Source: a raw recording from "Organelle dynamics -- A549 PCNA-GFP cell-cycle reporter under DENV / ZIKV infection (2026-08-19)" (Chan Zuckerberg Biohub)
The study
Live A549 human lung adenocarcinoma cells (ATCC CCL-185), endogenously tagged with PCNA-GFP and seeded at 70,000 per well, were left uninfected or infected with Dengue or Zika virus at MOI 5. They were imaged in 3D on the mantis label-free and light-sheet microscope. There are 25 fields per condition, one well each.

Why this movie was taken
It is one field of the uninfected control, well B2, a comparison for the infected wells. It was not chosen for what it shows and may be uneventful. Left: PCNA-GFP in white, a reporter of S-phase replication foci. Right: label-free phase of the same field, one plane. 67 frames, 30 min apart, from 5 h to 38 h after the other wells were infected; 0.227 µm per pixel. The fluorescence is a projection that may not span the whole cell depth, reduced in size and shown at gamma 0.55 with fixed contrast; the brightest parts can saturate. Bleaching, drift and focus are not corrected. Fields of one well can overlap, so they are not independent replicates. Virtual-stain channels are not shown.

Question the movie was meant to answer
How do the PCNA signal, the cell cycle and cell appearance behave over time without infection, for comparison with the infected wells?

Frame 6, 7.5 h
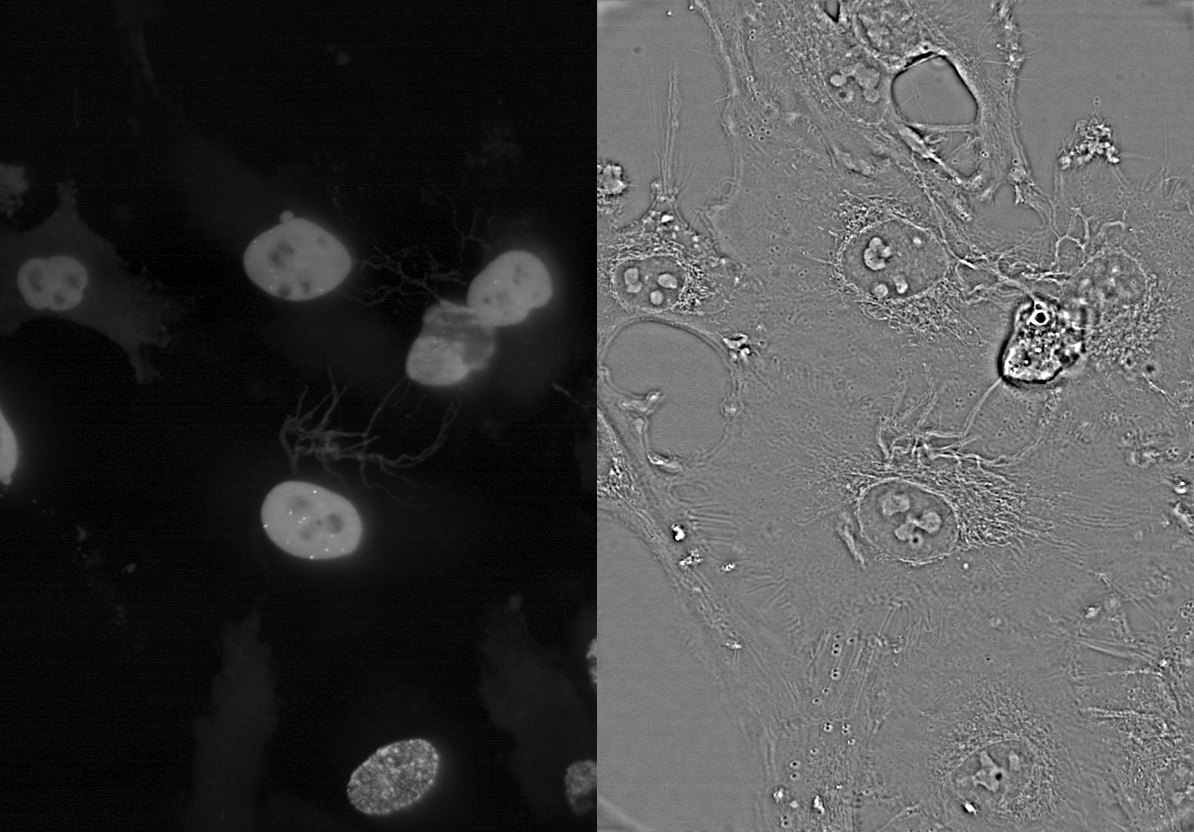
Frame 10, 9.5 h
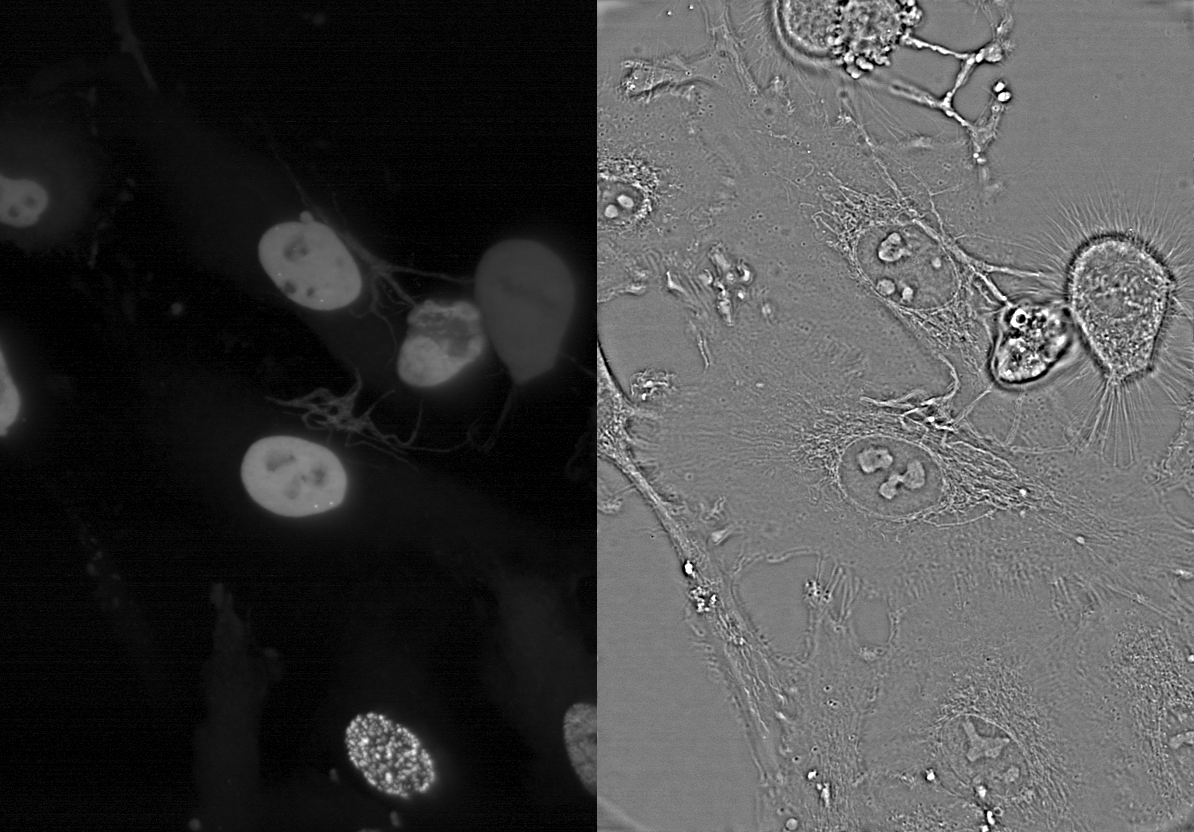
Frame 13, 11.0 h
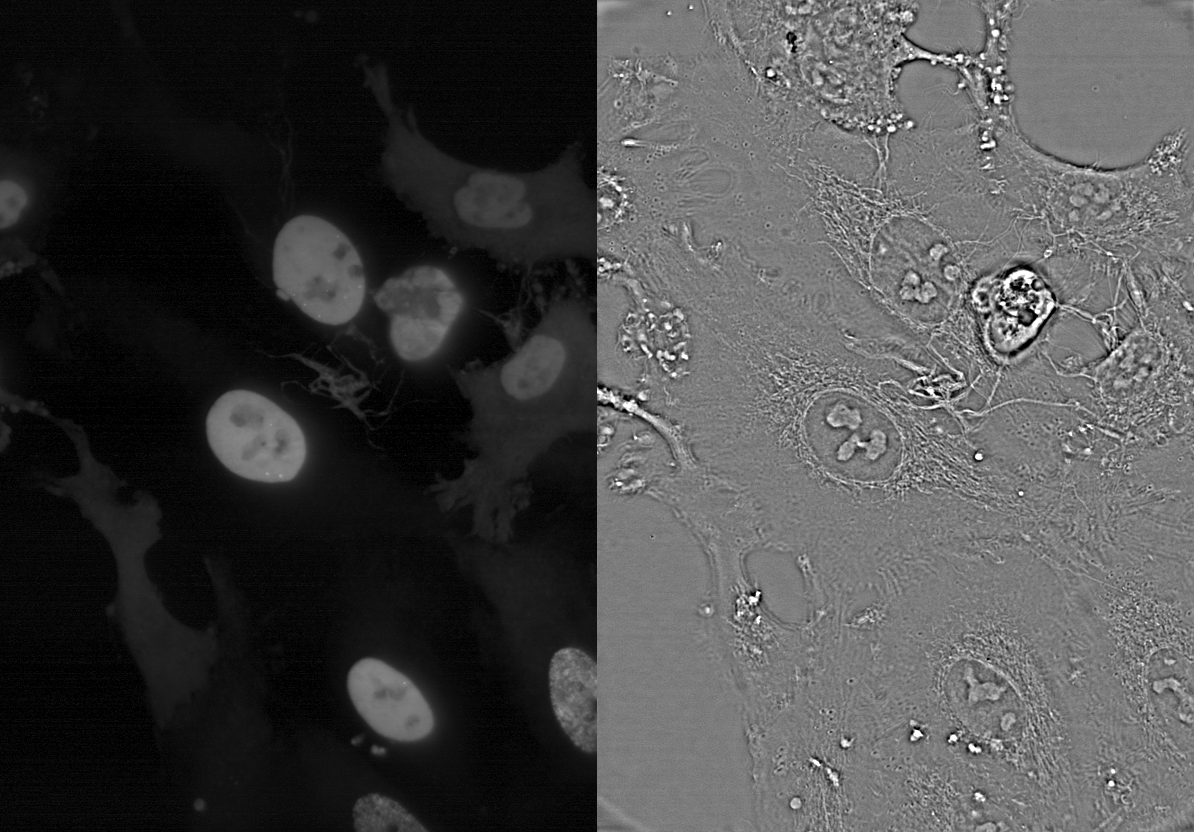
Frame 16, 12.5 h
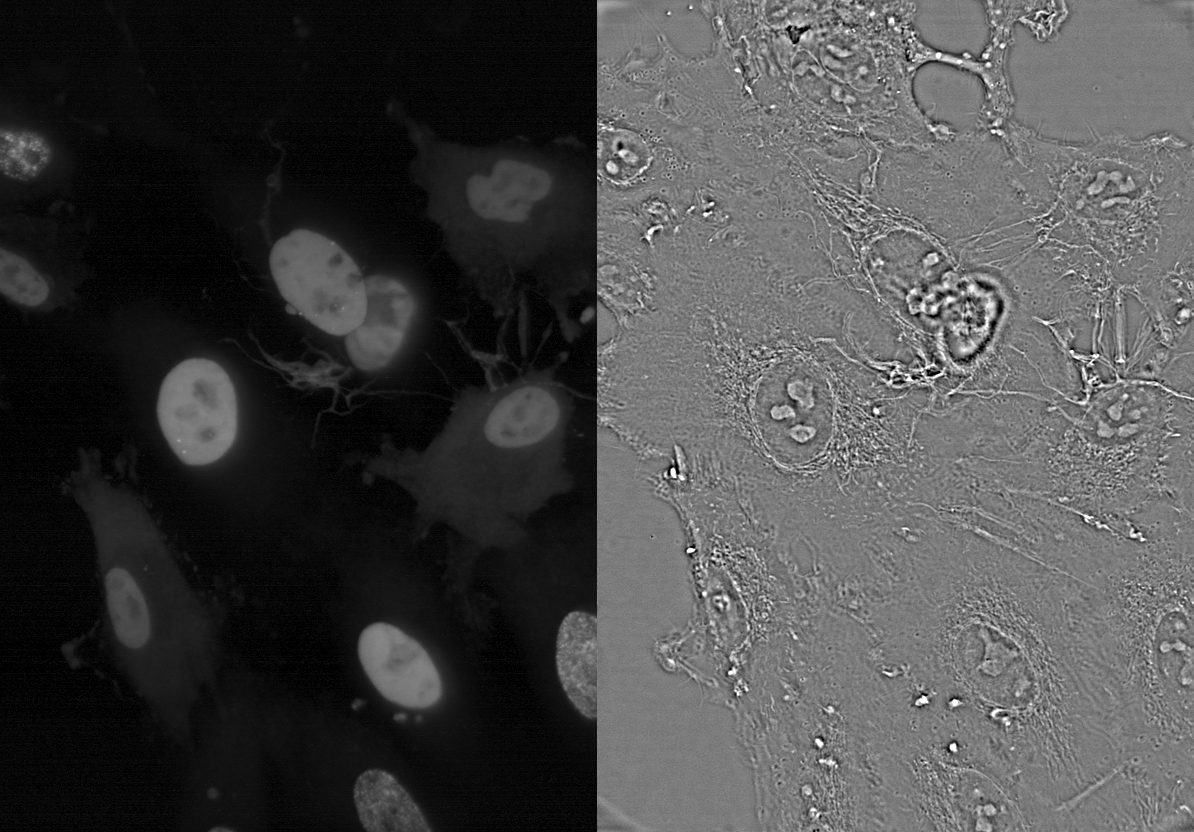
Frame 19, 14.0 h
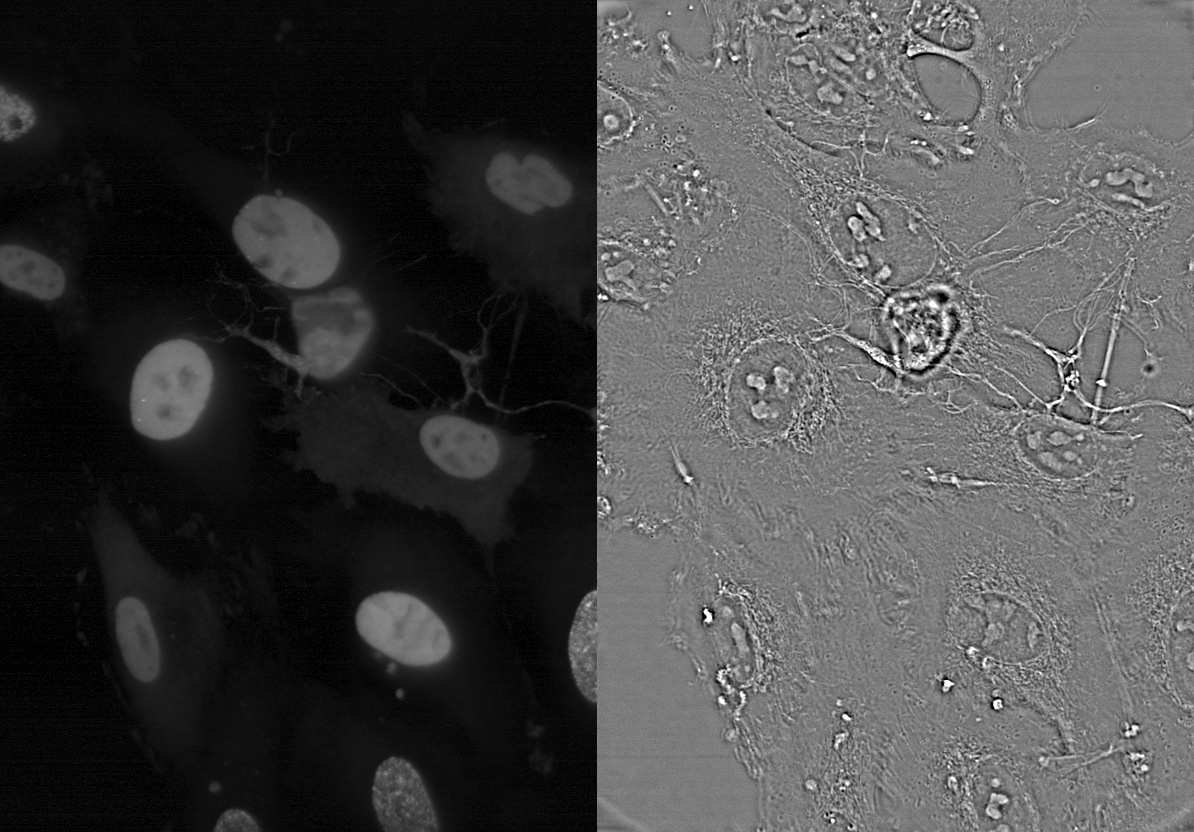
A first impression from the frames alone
A post-S nucleus stays undivided for 30.5 h and its diffuse PCNA appears to drop toward G1 levels. Seen: this nucleus finishes S by 7.5 h and never rounds up or refires. At first it is as bright as G2 nuclei, but by about 21-25 h it looks clearly dimmer than the two nuclei that had just entered G2, and closer to G1 nuclei. Because fresh G2 nuclei are bright at the same time, bleaching common to the field does not easily explain the drop, although cumulative exposure of old protein could. Known: damaged G2 cells can skip mitosis and enter a tetraploid G1-like state. Inferred: this may be such an exit.

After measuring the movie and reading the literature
One replicated cell stays undivided; its dimming is uncertain
In an uninfected culture, one of 36 cells seen finishing DNA copying then stayed undivided for 30.5 hours, while most divided in about four; much of its apparent loss of the PCNA signal comes from uneven illumination, and its total stays near that of freshly copied cells rather than one uncopied cell per time point.

What fails comes first. The claim that this nucleus's PCNA drops toward G1 levels is not supported. Tests that would decide between a long G2 and an exit from the cycle (cyclins, p21, DNA content) cannot be run on these data.

What holds is the long wait. In five control movies I found 36 ends of S phase. In 29, mitosis followed, after 1.5 to 12 h, 28 of them within 8 h, median 4.0 h. Seven were not seen to divide, of which four were simply lost or unfinished within 5.5 h. Three waited more than 13 h, and one of 36, this nucleus, stayed undivided for 30.5 h, with no new S phase. It touches the left edge from f43. The fates were read by eye, some nuclei are cut by edges, and same-well fields can overlap. Another nucleus here waited at least 10 h, then rounded.

The dimming is partly an imaging effect. Nuclei dim towards the top and bottom of the field, seen both as they move and within single nuclei, and the target drifts towards the top. Its steepest fall coincides with that movement and a field-wide dip. The correction is itself uncertain. The profile from this movie's own nuclei leaves total PCNA at 0.92 of its early value at f36 and 0.71 at f40; the other movies' profile gives 0.77 and 0.62. The bootstrap values 0.65, 0.80 and 0.60 do not form a steady fall; the plateau appears only with an added field term. Either way the total is 0.74-1.14 of fresh G2 nuclei (two, then one) and four to five times one G1-like nucleus per time point.

Could processing cause this? The projection may omit part of the nucleus, so a change in height or focus could lower brightness, and neither is testable here; gamma was undone before measuring, and saturation is negligible after S (0 saturated pixels in sampled frames 6-67). Neither projection nor the 30 min interval easily hides a division, as the same single nucleus continues.

A few puncta persist for hours after S, but nucleus #30, other5 t2, shows them too, so they are not specific. Bleaching of old protein remains possible.

The nearest opened work, PMC5364389, uses endogenous PCNA and reports G2 arrest with high p21, rare in unperturbed cells; PMC12316910 shows induced collapse from G2 to a tetraploid G1. What is left as new is one unmarked, untreated A549 example. The finding extends to that cell only, not to A549 cells or to infection. For users of the archive, vertical position should be corrected before PCNA brightness is compared.

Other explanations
States, roughly exclusive: prolonged G2 or checkpoint arrest, about 50% (for: total near G2; against: 30.5 h against a median of 4.0 h). Exit to a tetraploid G1-like state, the reader's reading, about 25% (for: duration, lower mean; against: total 4-5 times a G1-like nucleus, though PCNA need not scale with DNA). Quiescent or senescent withdrawal from G2, about 25%; marker-free, not separable from exit.
Dimming, separately: illumination and field change as the whole cause, about 30% (for: own-movie profile leaves 0.92 at f36; against: 0.71 at f40). Bleaching of old protein: possible; fresh G2 nuclei that have just made PCNA are an imperfect control. Partial-depth projection or focus: possible, see report. Phototoxic or culture stress as the trigger: untested; main t0 rounded for about 12 h and then formed a micronucleated cell.

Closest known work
Nearest opened: PMC5364389 (passages), endogenous mRuby-PCNA and p21-GFP in RPE1; 8 of 32 aphidicolin-treated cells arrest in G2 with high p21, 'a phenotype rarely observed in unperturbed cells'. Same: PCNA-defined G2 arrest, rare without treatment. Differs: cell line and p21 measured.
PMC12316910 (opened, passages): damage-induced G2 collapse to tetraploid G1, G2 20.5 h against 6.0 h; FUCCI, RPE1. Differs: induced, marked.
PMC5464964 (opened, passages): endogenous PCNA falls gradually over 48 h of serum starvation. Differs: starvation, not a post-S stall.
PMC7619399 (opened, passages): cyclin E-induced mitotic bypass and re-replication. Differs: no new S here.
PMC5418196 (opened, passages): damage-induced exit from G2 with cyclin B1 loss.
PMC6156224, PMC10620154 (abstracts only).
Left as new: only one more untreated example, in A549 and without markers.

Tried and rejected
Background flat field: dominated by cells. Two-dimensional polynomial fit: R2 0.11-0.16, replaced by a separable fit with bootstrap; that fit is also empirical. Bleaching or ageing control: no other fully visible nucleus of matched age; 5-6 h after S the target's corrected mean is 0.95 and 12 others span 0.79-1.20, so no early fall sets it apart; at 12 h target 0.73, other2 t1 0.84 (some of these are track changes at edges). My earlier figures '3-6 h' for neighbours and '75-95% of G2' are replaced by the counts and both profiles of a check. Rejected as repeats: other2 t4 (large, smooth, no S seen), other4 t31 (track switches nuclei at the edge), other5 t0 (12 h, then apparent rounding at the edge).

